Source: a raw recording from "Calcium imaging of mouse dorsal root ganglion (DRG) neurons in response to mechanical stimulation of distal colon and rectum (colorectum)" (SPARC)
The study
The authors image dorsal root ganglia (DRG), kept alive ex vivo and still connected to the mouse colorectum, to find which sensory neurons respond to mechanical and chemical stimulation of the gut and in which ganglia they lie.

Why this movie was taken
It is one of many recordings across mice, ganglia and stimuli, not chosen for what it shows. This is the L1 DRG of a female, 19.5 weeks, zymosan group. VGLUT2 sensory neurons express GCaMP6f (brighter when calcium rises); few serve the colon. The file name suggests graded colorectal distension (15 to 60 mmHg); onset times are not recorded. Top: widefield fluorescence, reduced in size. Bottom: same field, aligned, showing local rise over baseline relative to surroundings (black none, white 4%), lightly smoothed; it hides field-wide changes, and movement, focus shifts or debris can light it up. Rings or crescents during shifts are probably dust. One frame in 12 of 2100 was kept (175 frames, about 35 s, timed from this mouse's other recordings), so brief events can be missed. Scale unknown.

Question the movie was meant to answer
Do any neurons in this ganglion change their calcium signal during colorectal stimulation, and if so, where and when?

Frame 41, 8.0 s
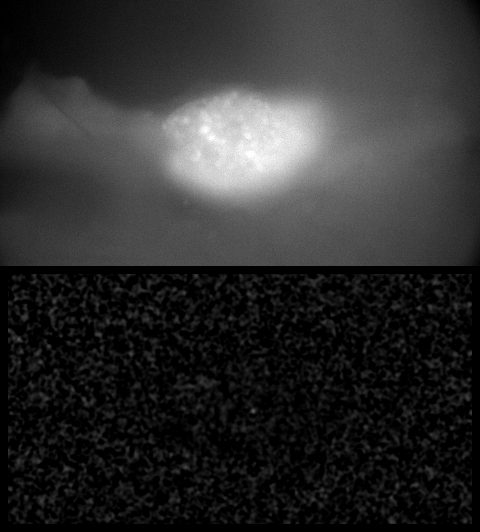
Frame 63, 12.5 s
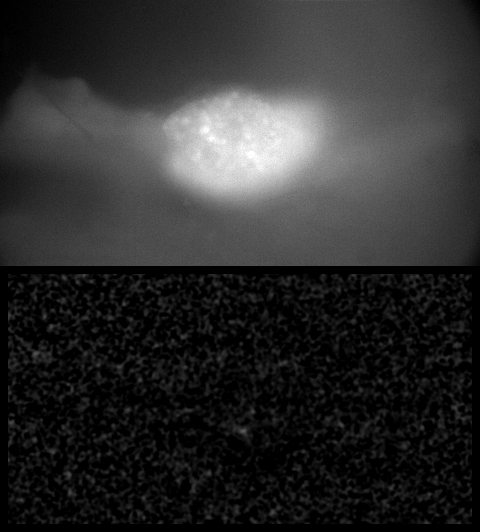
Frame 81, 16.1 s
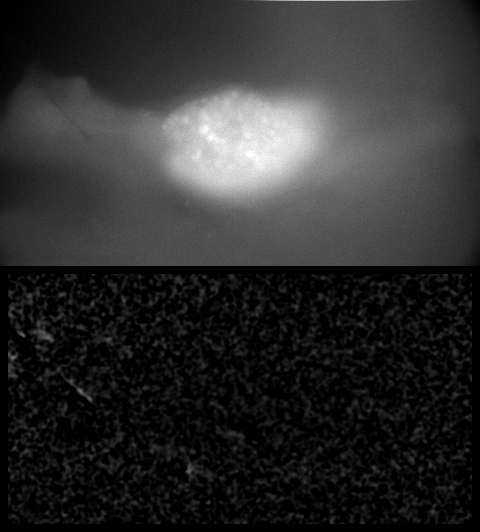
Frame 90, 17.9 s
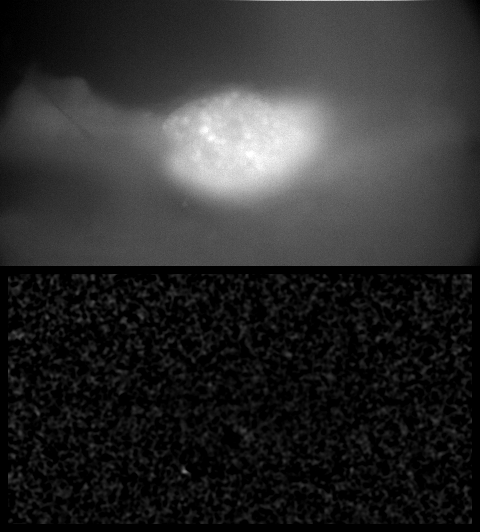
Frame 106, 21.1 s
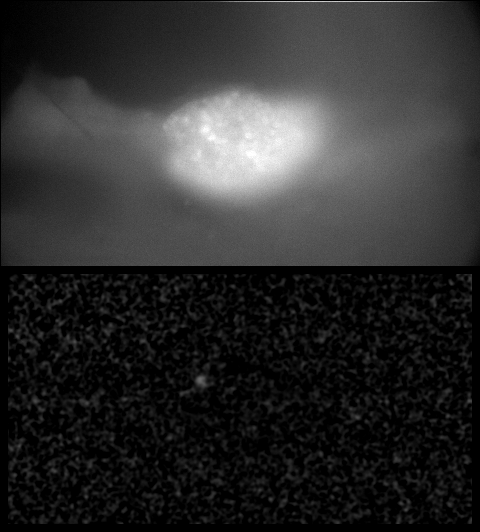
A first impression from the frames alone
The upper-ganglion site is raised inside every inferred pressure hold and quiet between them, as a slowly adapting partner to the central cell would be. Seen: the site rises from about 8 to 11 s, faintly from 15.1 to 17 s, strongly from 19.7 to about 25 s and weakly near 26.5 to 29 s, and is near baseline in between. Inference: if steps began near 6.7, 13.2, 19.6 and 26.0 s and lasted about 5 s, each rise falls within one hold. The faint 15 to 17 s rise, which the notes thought too weak to interpret alone, gains meaning from this timing. The broad, slow signal fits an out-of-focus soma firing repeatedly. Together the two cells would separate held stretch from change in stretch within one L1 ganglion. Caveats: the delays differ (over 1 s in the first two holds, a few tenths of a second in the third), two of the rises are weak, and the site also brightens under mucosal flow.

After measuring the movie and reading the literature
One ganglion cell answers some gut-stretch steps
A blurred spot in one mouse ganglion, probably a nerve cell slightly out of focus, brightens clearly in two, and weakly in a third, of four likely gut-stretch steps in both stretch recordings, and also when fluid runs over the gut lining, but it does not behave as a plain steady-stretch sensor.

The claim that this site is raised in every pressure hold does not stand. It is firm in holds 1 and 3 in both distension recordings. Hold 2 shows only a late rise, and hold 4 is unreliable: 0.47% above the preceding gap here, -0.39% in the repeat. Whether the site is slowly adapting cannot be tested, because no pressure record exists.

The site itself is real. It is a compact blob with no dark partner, at the same tissue position in 4 of 4 recordings of this ganglion. Its contrast between holds and gaps exceeds all 37 other bright blobs in each distension recording, and shifting its trace in time matches the hold pattern as well only rarely (p 0.029 in each, 0.0009 jointly).

The reader took hold times partly from the central cell. Dust on the optics gives an independent clock: two tissue displacements of about 5 s, 6.5 s apart, consistent with the 5-s steps in the source Methods. Holds 1 and 2 are extrapolated.

The site also rises 1.4-1.5% in 2 of 2 mucosal-flow recordings, where of the other bright blobs only the central cell exceeded it, and in only one of the two. The simplest reading is one colorectal sensory neuron, slightly out of focus, driven by both stretch and flow. That it is a single soma and that firing drives it are inferences.

Motion remains the main rival. Small uncorrected shifts could give 0.5-1% here, and the change map correlates weakly (0.18-0.33) with image gradients. Against it, the map does not resemble blur, the signal is weakest when movement is greatest, and holds 1 and 3 survive nuisance regression, though holds 2 and 4 do not. Axial movement cannot be excluded without a reference channel.

A plain tonic sensor fits badly. Half-rise takes 1.35-3.5 s in holds 1 and 2 but under 0.5 s in hold 3, and in this movie hold 1 ends early. Slow filling, contraction, fatigue or loss of focus could each be involved; none is tested. One flow recording has an extra rise at 18-20.5 s that the other lacks.

The partnership with the central cell is weak. It peaks at 3 of 4 starts in the repeat (p 0.061); the 4 of 4 here is circular, and most of its peaks fall elsewhere.

The nearest paper opened, PMC7991386, already lists neurons answering both stimuli in thoracolumbar ganglia, although a review puts that class only in the mouse pelvic pathway. What is left is the timing of one site in one mouse.

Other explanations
1) MOTION OR FOCUS ARTEFACT (about 15%). For: a 0.2 px uncorrected shift could give up to about 0.5% and 0.5 px about 1% here, as large as the hold 2 and 4 signals and part of hold 1; the change maps correlate with image gradients at 0.18-0.33 in all four recordings; site and displacement correlate at -0.2 to -0.4 on some axes. Against: correlation with a blur map is -0.00 to 0.09; simulated blur gives 0.04-0.97% falls and sharpening 0.2-0.9% rises, below the 1.5-2.3% peaks; movement is greatest in hold 4, where the site is weakest; 0 of 37 other bright blobs in either distension recording show its hold contrast. Axial movement at one depth is not excluded.

2) DUST CRESCENT (under 3%). Crescents are arcs at other places, mainly at 26-31 s. Dust moves by no whole pixel in holds 1 and 2.

3) COLON CONTRACTION OR SLOW FILLING AS THE DRIVE (about 30%, compatible with a real neuron). For: late, variable onsets in holds 1 and 2; a further 0.90% rise at 18-20.5 s in Lyr1 shear (0/1145 as high), 0.09% in Lyr2 shear. Against: prompt start of hold 3 in both repeats. Untested.

4) SPONTANEOUS FIRING THAT HAPPENED TO COINCIDE (about 5%). For: the extra rise in Lyr1 shear. Against: circular shift, joint p 0.0009.

5) SEVERAL OVERLAPPING CELLS OR FIBRES: not separable at this resolution.

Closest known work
Nearest: PMC7991386 (opened). Same preparation and stimuli, and neurons responding to both distension and shear are a listed class in TL and LS ganglia. What is left as new: only the within-step timing (late in holds 1 and 2, prompt in 3, failing in 4) of one site. PMC6513768 (opened): earlier GCaMP6f study of L5-S1 with the same four classes and 5-s steps; not L1, no adaptation types in passages read. PMC6288476 (opened, passages): review saying pelvic muscular afferents adapt more slowly than splanchnic ones and that mouse muscular/mucosal afferents occur only in the pelvic pathway; a dual responder in L1 differs from that but not from PMC7991386. PMC12401814 (not opened, opening only): tracing of the two pathways.

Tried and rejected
Phase-correlation dust tracking failed on a library option, replaced by template correlation. Regression on nuisances may remove stimulus-locked signal; it left holds 1 and 3 positive and 2 and 4 at or below zero. The sliding four-hold grid peaks at starts of about 6.0-6.8 s in main and 6.0-6.4 s in Lyr1 against the assumed 6.7 and 5.7 s, so timing is uncertain by some tenths of a second. The fourth rise was rejected; the second was kept only as a late, weak rise. The central cell's best lag between repeats was 4.4 s (r 0.52) and r 0.29 at 0.95 s, so its whole trace is not step-locked.

Could processing have made it? Traces were taken from the top panel, not from our contrast panel, so display smoothing and local normalisation did not create them. The deposited file had been aligned already (dust and edges move), then reduced in size and cut to 1 frame in 12; single-spike transients could be missed or aliased, but rises of 1-5 s seen over many frames could not come from that. Residual alignment error is the remaining route (rival 1).

